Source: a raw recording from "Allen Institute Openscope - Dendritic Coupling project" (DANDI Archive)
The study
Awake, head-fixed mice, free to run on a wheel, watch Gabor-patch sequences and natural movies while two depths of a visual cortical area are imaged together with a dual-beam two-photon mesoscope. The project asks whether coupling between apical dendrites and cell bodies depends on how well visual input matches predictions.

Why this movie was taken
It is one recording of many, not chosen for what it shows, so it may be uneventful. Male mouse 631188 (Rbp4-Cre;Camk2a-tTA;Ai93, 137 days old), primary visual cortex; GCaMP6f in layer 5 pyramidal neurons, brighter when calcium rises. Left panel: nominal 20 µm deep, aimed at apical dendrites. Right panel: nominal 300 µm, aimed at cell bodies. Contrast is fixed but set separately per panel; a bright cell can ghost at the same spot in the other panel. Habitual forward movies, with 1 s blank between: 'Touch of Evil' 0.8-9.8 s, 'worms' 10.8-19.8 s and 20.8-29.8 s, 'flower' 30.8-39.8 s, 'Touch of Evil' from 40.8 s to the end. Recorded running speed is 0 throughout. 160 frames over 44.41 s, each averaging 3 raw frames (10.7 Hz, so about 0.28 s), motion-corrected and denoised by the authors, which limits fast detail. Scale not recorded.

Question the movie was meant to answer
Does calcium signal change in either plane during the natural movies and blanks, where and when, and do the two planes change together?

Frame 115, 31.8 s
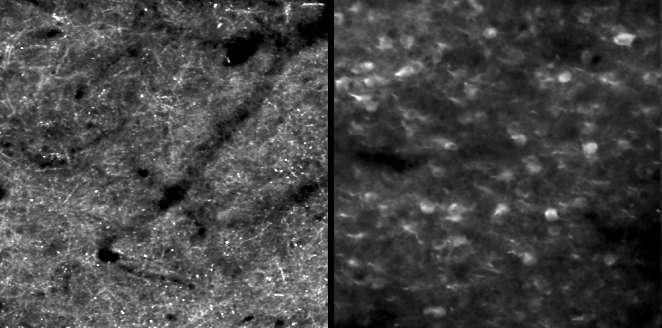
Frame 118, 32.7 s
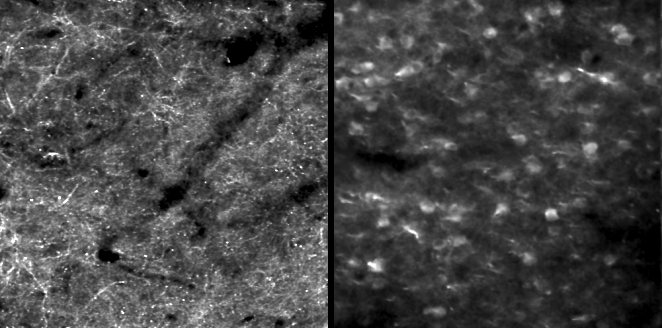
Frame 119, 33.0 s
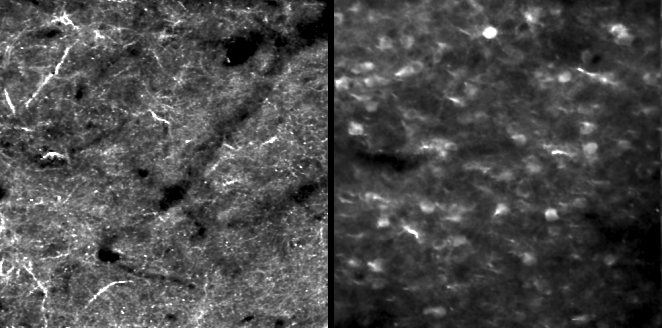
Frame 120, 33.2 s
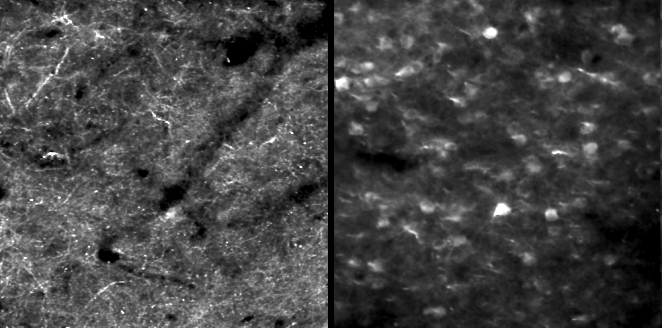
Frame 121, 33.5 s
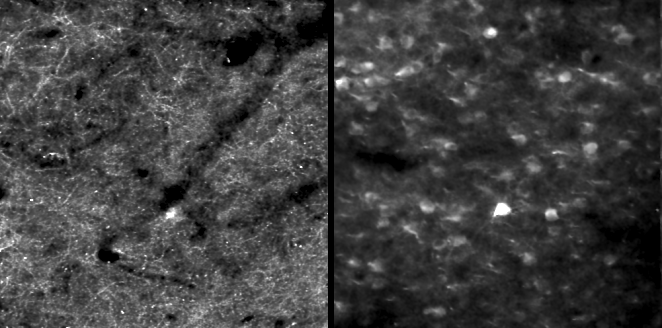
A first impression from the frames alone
Staged recruitment: scattered puncta, then branch groups by region, then near-synchrony in both planes. Frames: puncta brighten at 31.3-31.8 s, branch groups join region by region at 32.1-32.7 s, both planes peak at 33.0 s, and most of it fades by 33.2-33.5 s. This is the only broad event in the recording. Inference: the puncta may be axonal boutons or spines carrying shared input that builds over more than a second until dendrites spike. Arousal change or slight axial motion remain alternatives, and it happened once.

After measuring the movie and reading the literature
Staggered burst of layer 5 activity, both depths
In one recording, about half a second after a film clip starts, scattered bright dots and a few nerve-cell branches light up, and some 1.5 seconds later many more branches and cells light up at both depths; the sequence is real in this one event, but whether the dots drive the later burst could not be tested.

The mechanism is untested: this file shows one event, one indicator and one showing of the clip, without pupil or face data. What follows is about this event.

Soon after 'flower' begins, this V1 field shows its largest burst. At frame 119 active area is 3.9% in the shallow plane and 7.2% in the deep one, 20 and 35 times the medians, and the planes rise together (r=0.92). Lateral shift stays at 0.1 px or less and thin processes light at different times. Axial motion is unlikely but not measured: the background pattern is least like its average at frame 119.

The burst is staggered, as the first reader said. Puncta begin about 0.5 s after clip onset; 128 puncta have median half-rise two frames, about 0.55 s, before 37 branch pieces (p=0.0014; tiles p=0.03, 5 of 15 reversed). Cutting branches into punctum-sized bits leaves the gap, so size is not the reason. Shallow onsets form two groups, earlier on the right. Averaging and denoising could alter the lag but hardly the regional order.

The order is loose. Of 37 branch pieces 12 start before frame 116, as do 14 of 34 large deep pieces; 64 of 128 puncta rise later. Later branches stay near baseline until frame 117 and then jump, so they show no build-up themselves. This favours two overlapping groups of layer 5 processes, about 60%, timed by the clip or by state.

Against me: puncta lead overall, and large deep pieces tend to follow them (p=0.059), so deep cells may lag. My test of whether early puncta sit on later branches found nothing, but late puncta, meant as its positive control, are also at chance (15.0% against 14.9%), so it cannot exclude spines. Bouton-driven recruitment stays possible, about 20%.

Elsewhere, 2 of 5 movies have broad joint events, both in other mice; puncta lead in 2 of 6 windows there, one depending on the baseline. Neither of this mouse's two other movies shows a similar event at +2 s in 'flower', though fields differ.

Nearest opened paper: PMC6974354, whole-tuft, soma-coupled events in single V1 layer 5 neurons. PMC13612898 reports input rising around tuft spikes in premotor cortex. What remains new is an order within one population event. No paper from this dataset was found.

Raw-rate onsets over all 'flower' repeats, with pupil, face and axial-shift data, would decide.

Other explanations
1. First reader: puncta are boutons or spines carrying shared input that builds until dendrites spike (about 20%). For: overall order in this event (p=0.0014; size-matched p=2e-6, pieces not independent); borderline deep lag. Against: 12 of 37 branches are early; 64 of 128 puncta are late; order in only 2 of 6 windows elsewhere; later branches do not ramp. My location test does not count: early puncta lie near later branches no more than chance (3.1% within 6 px, 6.2% expected), but late puncta are at chance too (15.0%, 14.9% expected), so the measure never found a positive case, and segmentation merges dots touching a branch. I withdraw the earlier claim that this excludes spines.
2. Arousal or movement without running as the driver of the size (about 35%, compatible with the best reading). For: single event, both planes, diffuse rise (quiet left pixels 72.8 to 79.6). Untested: no pupil or face data.
3. Axial motion (about 5%). For: quiet-pixel correlation is lowest at frame 119. Against: distinct thin structures with separate onsets; lateral shift 0.1 px or less. Not directly measured.
4. Cross-plane ghosts: a few co-located pieces, under 5% for the whole event.
5. Denoising, 3-frame averaging or excerpting creates the order (about 7%). Averaging can blur about one 0.28 s frame and denoising may blur more; the gap is about two, and consecutive frames in the window differ more than usual (3.2-7.0 from frame 113 on, median 2.5), so they are not copies. It could change the exact lag. It does not explain the regional order. Raw frames were not available.

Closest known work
Nearest: PMC6974354 (opened at passages). Same: V1 layer 5, whole-tuft calcium events coupled to soma. Differs: sparse single neurons. Left as new: only a within-event order across many labelled processes, in one event.
PMC13612898 (opened at passages): synaptic input rises for hundreds of ms around tuft spikes. Same: prolonged input near tuft events. Differs: premotor cortex, glutamate sensor, input specific to the spiking dendrite.
PMC8397750 (opened at passages): V1 natural-movie responses are sparse, timed episodes with variable gain. Differs: not layer 1, many repeats.
PMC10192216, PMC10860604 (opened at passages): same line, layer 5 dendrites and somata; other stimuli.
PMC8918919 (abstract in search only): visual responses of thalamic axons in V1; a lead, not the labelled class.

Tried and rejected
Rejected as cause: lateral motion, repeated frames, saturation; piece size as the source of the order; a generic clip-onset response of early puncta (0 of 4 other onsets, mean z 0.4 or below).
Not decided: axial motion (indirect only); spine location test (no working positive control); a +2 s 'flower' response, not seen in the same mouse's 2 other movies but fields differ; nearest-neighbour clustering of early puncta, borderline (13.6 px, null 13.4-21.2).
Failed as a rule: puncta first (2 of 6 windows; in a check, 1 of 10 testable windows other than this event).

